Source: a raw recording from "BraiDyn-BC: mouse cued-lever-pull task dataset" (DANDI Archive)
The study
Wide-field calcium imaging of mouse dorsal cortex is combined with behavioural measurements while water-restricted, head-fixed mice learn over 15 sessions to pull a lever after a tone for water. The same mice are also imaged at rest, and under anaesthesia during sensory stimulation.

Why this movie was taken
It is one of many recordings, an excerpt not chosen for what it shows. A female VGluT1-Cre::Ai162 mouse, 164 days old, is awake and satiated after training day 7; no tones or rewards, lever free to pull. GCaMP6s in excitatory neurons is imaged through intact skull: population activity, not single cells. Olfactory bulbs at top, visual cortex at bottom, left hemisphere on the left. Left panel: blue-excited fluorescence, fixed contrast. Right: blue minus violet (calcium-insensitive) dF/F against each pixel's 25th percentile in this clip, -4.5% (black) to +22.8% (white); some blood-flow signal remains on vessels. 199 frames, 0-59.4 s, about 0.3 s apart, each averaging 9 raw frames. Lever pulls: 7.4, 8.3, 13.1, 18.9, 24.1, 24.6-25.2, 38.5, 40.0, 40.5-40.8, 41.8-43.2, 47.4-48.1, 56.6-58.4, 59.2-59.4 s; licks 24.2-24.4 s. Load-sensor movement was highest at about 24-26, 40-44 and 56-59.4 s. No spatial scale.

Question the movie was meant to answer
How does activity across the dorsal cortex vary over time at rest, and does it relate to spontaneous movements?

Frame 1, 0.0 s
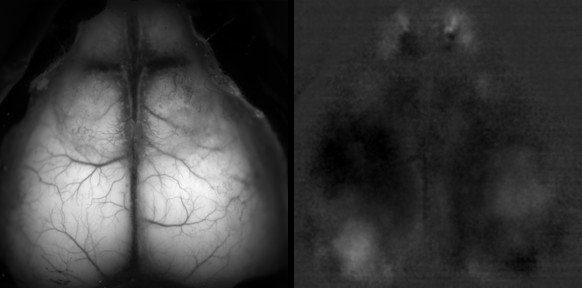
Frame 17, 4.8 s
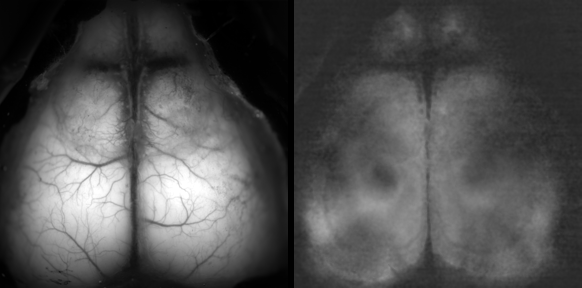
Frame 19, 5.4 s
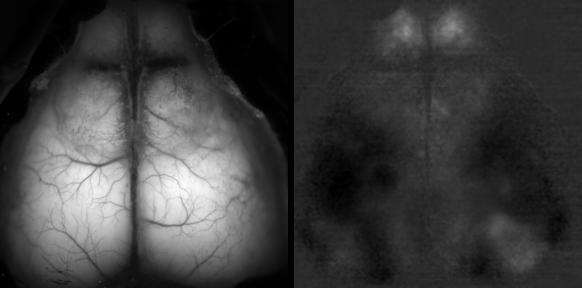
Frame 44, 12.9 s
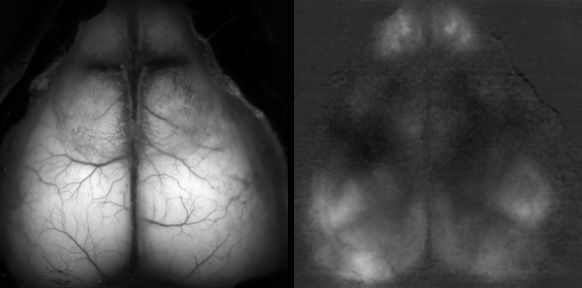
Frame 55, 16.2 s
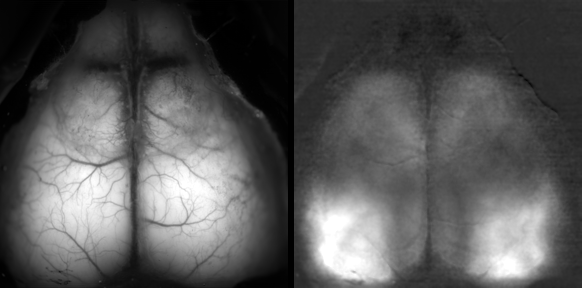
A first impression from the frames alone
A paired visual-cortex module switches on alone or stays quiet inside active surroundings. The left patch is the main active spot at 0.0 s, and an overlapping, slightly more medial focus is weakly active at 55.8 s. Roughly the same place is a dark hole at 16.8-17.1, 32.1 and 35.1-35.7 s while neighbouring visual cortex is equal or brighter. The mirror patch on the right is active by itself at 5.4 and 20.1 s but dark at 32.1 and 52.5 s. Both polarities at one site argue against a fixed optical shadow, which the earlier note left open. Inference: part of primary visual cortex, perhaps one retinotopic zone, has its own drive or undershoots locally after strong firing, so visual surges may mostly belong to the surrounding higher visual areas.

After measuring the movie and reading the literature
A small visual-cortex zone departs slightly from its surround
In one resting mouse, a small zone of visual cortex is at times slightly brighter or darker than the cortex around it, and the matching zone in the other hemisphere tends to vary with it, but the zone still joins the large visual surges at full strength.

No eye data, retinotopic map or atlas was available, so the cause and the exact visual area are untested. Two tests went against a special module: neither the number of dark holes at the site (20 vs 18.8 frames) nor their left-right coincidence (8 vs 6.0; 11 vs 12.2; 5 vs 4.7) exceeds surrogates that keep only the stable spatial covariance.

What is seen is a left posterior site that is sometimes a bright focus and sometimes a dark hole. Dark centres at 17.1, 32.1 and 35.7 s agree to one pixel; bright centres at 0 and 56 s overlap it but lie about 6-16 pixels away. Departures are about 1-3% dF/F. In this clip the site is dark in 20 of 199 frames and bright in 18, about ten episodes each. The right side is looser: bright foci at 5.4 and 20.1 s are 36 pixels apart, and residuals there are uncorrelated.

The difference is mainly in blue light: blue alone had the event's sign in 55 of 57 site events, left and right together. Violet supplied about half the depth at 17.1 and 35.7 s, though almost none at 32.1 and 35.1 s.

With shared visual activity removed, the left zone has a right partner in three of three sessions of this mouse, and 8 of 9 seeds in three other mice pass a shift test. Violet shows the same pairing (0.82). It is four times smaller, opposite in sign and 0.6-0.9 s later, and blue pairing remains 0.78 once violet is removed. I infer local neural activity with its blood-flow response. Only one mouse was tested at this exact site.

The larger claim fails. The patch follows its ring at r about 0.98, slope about 1.0, without measurable lag, so surges do not belong mainly to surrounding areas. Post-surge undershoot is suggestive in two sessions and absent in the third, uncorrected; right dark frames do not follow surges (3 of 11).

Could processing make it? Subtraction deepens some holes. Averaging nine raw frames hides lags under 0.3 s. Smoothing and mean-regression shape the zone maps and force negative surrounds, but shift nulls passed through the same steps. The 60 s excerpt limits counts, and the 25th-percentile baseline sets zero, not polarity differences in time.

Nearest opened paper: PMC10174627 already describes small, often bilateral domains including V1; PMC6510533 describes bilateral ongoing activity. What remains new is a descriptive detail: the same zone as spot and hole.

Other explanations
1. Residual blood flow or a vessel as main cause: about 10%. For: violet supplies about half the depth at 17.1 and 35.7 s; violet has the same paired zone; pial branches nearby. Against: violet flat at 32.1 and 35.1 s; average violet contribution over 20 left dark frames is -0.08 against blue 1.72; delayed opposite sign.
2. Fixed optical shadow or gain deficit: about 2%. Against: both polarities and slope 1.00-1.05.
3. Undershoot or faster local decay after surges: about 20% as a contributor. For: post-surge drop p=0.03 and 0.02 (main left, right) and 0.03, 0.08 (rec_16130835); 15 of 20 left dark frames within 3 frames of a strong ring (base rate 0.57). Against: rec_16130845 p=0.44, 0.35 with opposite sign; right dark frames 3 of 11 (base rate 0.43); no multiple-test correction.
4. Surges mostly in surrounding higher visual areas: about 3%. Against: the patch joins surges at slope about 1, lag about 0.
5. Eye position or visual input to one retinotopic zone: about 30% as a driver, untested. Movement correlates weakly (r 0.14-0.44).

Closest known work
PMC10174627 (opened, passages), nearest: ICA of spontaneous wide-field calcium gives small sub-areal domains, including V1, often bilaterally symmetric and more alike within an animal. Same: stable local visual zone with a mirror partner. Differs: maps domains; does not describe one zone as bright spot and hole. Left as new: only this descriptive detail in one mouse.
PMC6510533 (opened, passages): ongoing awake activity is largely bilateral, less so in monocular V1. Differs: functionally mapped areas; no local holes.
PMC5550430 (opened, passages): focal V1 epileptiform events engage retinotopically matched areas. Differs: induced seizures.
PMC7179949 (abstract only): localised demixing method.

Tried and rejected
Patch leading or lagging its ring: lag within about 0.02 s, far below 0.3 s sampling. ICA of posterior cortex: mixed maps, not used. Uniquely variable site: 81st percentile only. Excess dark events at the site: none in three sessions. Left-right dark coincidence exceeded circular shifts but not covariance-preserving surrogates, so it is dropped as separate evidence. One right module for 5.4 and 20.1 s: rejected. Pairing as proof of calcium: rejected, since violet pairs too.

